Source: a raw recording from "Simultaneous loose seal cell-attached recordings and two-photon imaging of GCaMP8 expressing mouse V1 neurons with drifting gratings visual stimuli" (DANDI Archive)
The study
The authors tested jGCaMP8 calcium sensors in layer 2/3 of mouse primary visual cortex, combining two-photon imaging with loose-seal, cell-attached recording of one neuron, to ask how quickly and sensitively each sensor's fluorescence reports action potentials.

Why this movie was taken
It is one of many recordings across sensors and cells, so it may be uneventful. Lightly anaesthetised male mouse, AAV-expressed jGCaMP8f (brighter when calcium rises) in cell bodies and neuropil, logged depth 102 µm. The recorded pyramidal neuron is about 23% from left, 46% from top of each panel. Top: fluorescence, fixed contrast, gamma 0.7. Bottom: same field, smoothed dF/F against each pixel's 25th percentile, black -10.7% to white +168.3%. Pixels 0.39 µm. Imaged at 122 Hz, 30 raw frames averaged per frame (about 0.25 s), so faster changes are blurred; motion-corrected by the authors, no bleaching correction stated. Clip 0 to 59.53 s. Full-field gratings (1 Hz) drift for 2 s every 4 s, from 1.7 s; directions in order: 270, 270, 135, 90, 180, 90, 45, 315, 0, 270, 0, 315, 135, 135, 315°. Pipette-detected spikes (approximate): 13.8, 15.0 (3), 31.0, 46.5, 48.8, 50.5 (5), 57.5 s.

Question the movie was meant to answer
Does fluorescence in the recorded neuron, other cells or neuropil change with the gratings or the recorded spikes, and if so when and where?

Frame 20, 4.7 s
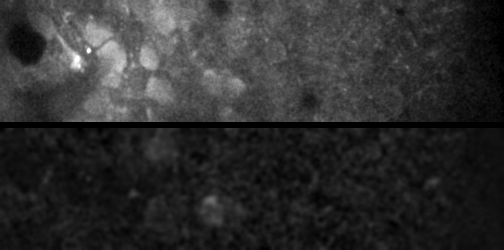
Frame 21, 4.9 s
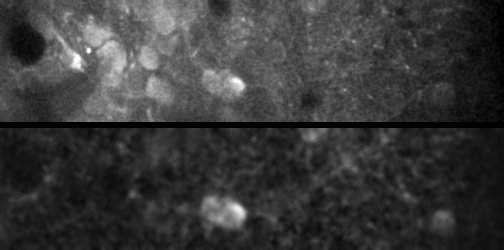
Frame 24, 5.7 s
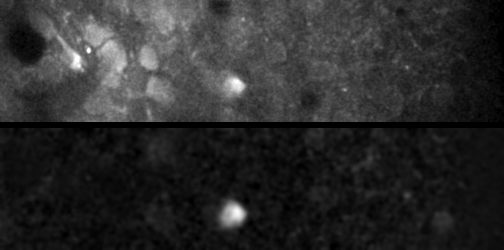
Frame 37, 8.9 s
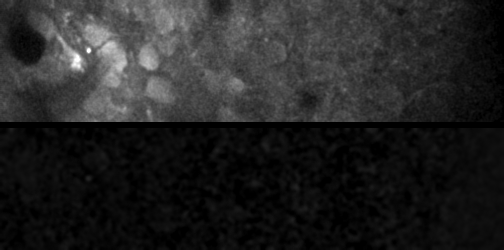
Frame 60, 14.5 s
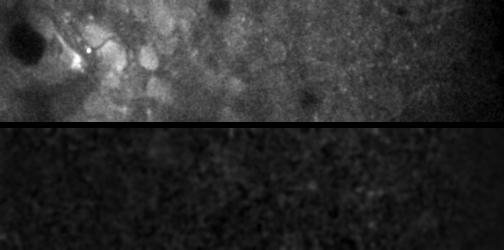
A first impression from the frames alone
One punctum starts its calcium events only between gratings. Seen: the same spot brightens at about 1.2, 3.9, 12.0, 19.9, 23.9, 25.6, 37.4, 48.0 and 49.2 s. The notes count ten clear onsets, all in blanks and six within 0.7 s of drift ending. The 19.9 s event lasts about 2 s with two peaks, while no soma joins. Established: offset responses and stimulus suppression both occur in V1. Inference: it may be a bouton, dendritic segment or vertical process that is suppressed by drift or excited when drift stops. If events were independent, with half the time blank, ten of ten would be unlikely, but the spot was chosen after viewing and one event has two onsets. The long two-peak event is also unusual for a single bouton and might be a local dendritic event.

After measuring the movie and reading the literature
A tiny process falls quiet whenever gratings move
In one recording of a lightly anaesthetised mouse's visual cortex, one small neuronal process began 18 of its 20 calcium flashes while the screen was plain grey and was almost silent while stripes moved, which fits a known class of cell that visual patterns suppress.

The tests that would decide the cause could not be run: there are no long grey periods or static gratings, no z-stack and no 122 Hz trace, and each direction appears one to three times. What can be tested is whether the first reader's spot really fires between gratings. It does, with exceptions. A process about 2.2 µm wide brightens by up to 233%. Of 20 onsets detected without reference to the stimulus, 18 fall in grey blanks; one small event starts 0.2 s into a grating and one straddles a grating's start. A fresh onset occurs in 12 of 14 blanks and 2 of 14 drifts (p = 0.006), whatever the aperture or background used.

A spot picked by eye could be lucky. Among 159 active structures, 0 of 1,000 rotations of stimulus phase produced any as biased. Weaker results must be told too: a circular shift of the trace gives only p = 0.03, the five largest onsets alone show no significant bias, and by mean level the spot stands out only modestly. Image shift, focus and field brightness do not follow it. Frame averaging blurs timing by a quarter of a second but cannot lock events to a 4 s cycle; the rest of the session was not seen.

The pattern fits a neuron that strong full-field patterns suppress. The blank is mean-luminance grey. Two facts favour suppression over simple excitation at grating offset. Signal already under way falls faster once drift begins, to 0.36 of its value per frame against 0.79 in blanks (14 and 43 frames, p = 0.0006, frames not independent). And although 8 of 18 blank onsets come within 0.6 s of drift ending, 7 come at 1.3 s or later. A contribution from offset excitation remains. The reader's local dendritic event is weak: two peaks in two seconds can be two bursts. Dendrite, bouton and cell type are untested.

No matching case survives correction in five other movies. Three weaker look-alikes in two other mice were picked after scanning and may be chance.

The passages I read of the source paper measure cell bodies and do not report this. The response class is known: suppressed-by-contrast cells occur in mouse V1, and high-contrast gratings of all directions suppress many VIP cells in awake mice. What remains new is small: one clean example, in one unidentified process, under light anaesthesia.

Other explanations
1. Chance plus picking after looking: about 5%. For: events recur near multiples of 4 s (circular-shift p 0.03). Against: 0 of 1,000 rotations over 159 spots.
2. Motion, focus, screen light or processing: about 2%. Shifts have SD 0.03 px and do not follow the trace (r -0.10, 0.04); template similarity r 0.02; field-mean r -0.17. Averaging 30 frames blurs onsets by 0.25 s, so the two borderline onsets could move to either side of a boundary, but it cannot create a 4 s lock. The dF/F baseline is fixed per pixel and the result also holds in the intensity panel without ring subtraction. The clip is 7,290 of 19,520 raw frames; the rest was not seen.
3. Offset or rebound excitation alone: about 18%. For: 8 of 18 blank onsets within 0.6 s of drift ending. Against: 7 of 18 come at 1.3 s or later, and signal is cut short at drift onset. A mixture with suppression is possible.
4. Spontaneous rhythm or up states stopped by gratings: about 10%. Paired events 1.2-1.7 s apart fit; the field mean does not follow the spot. This is a variant of suppression at the network level.
5. Bouton: about 40%. The core and halo rise together (r 0.91, no lag), which suits a structure running through focus, but optical blur is unknown.
6. Local dendritic event: about 10%. A top-edge spot in the same column, 21 µm away, follows in the first half (r 0.72) but not the second (r 0.03). Branch, focus shift and edge effects are all open.

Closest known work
Nearest opened: PMC7591255 (passages). Full-field 1 Hz, 0.04 cycles/degree, 2 s gratings of all directions suppress a substantial fraction of VIP neurons in mouse V1 at high contrast; rare in other Cre lines. Same: stimulus and lack of direction preference in the suppression. Different: awake, known cell type, known contrast, population data. Left as new: only that one unidentified fine process in lightly anaesthetised V1 shows the pattern.
PMC6119723 (opened by passages): review citing suppressed-by-contrast cells in mouse retina, dLGN and V1. Same response class, not processes.
PMC4537103 (opened by passages): late response 0.4-2 s after a brief grating flash in awake V1; supports the rebound rival, different stimulus.
PMC6974354 (opened by passages): layer 5 tufts follow trunk and soma closely, and gratings raise their mean activity; so a suppressed tuft would be atypical, but a process may report its whole cell.
PMC5946730 (opened by passages): V1 cell types under grey screen and gratings; context.
PMC8918919 (search listing only): LPN axons in V1; relevant to the bouton rival.

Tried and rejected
- Motion, focus and screen light.
- Correlated spots at (68,437) and (53,449): correlation is lost after local subtraction (r -0.14, -0.24).
- Parent soma by pixel correlation: no clear one in the field.
- Mean-level ranking of 159 spots: first but only z 2.9, so not decisive.
- Pure offset response as sole cause: first onsets cluster early in 8 of 12 active blanks, but 7 of 18 blank onsets are late.
- Not testable here: direction tuning, 122 Hz kinetics, rest of the session, depth.

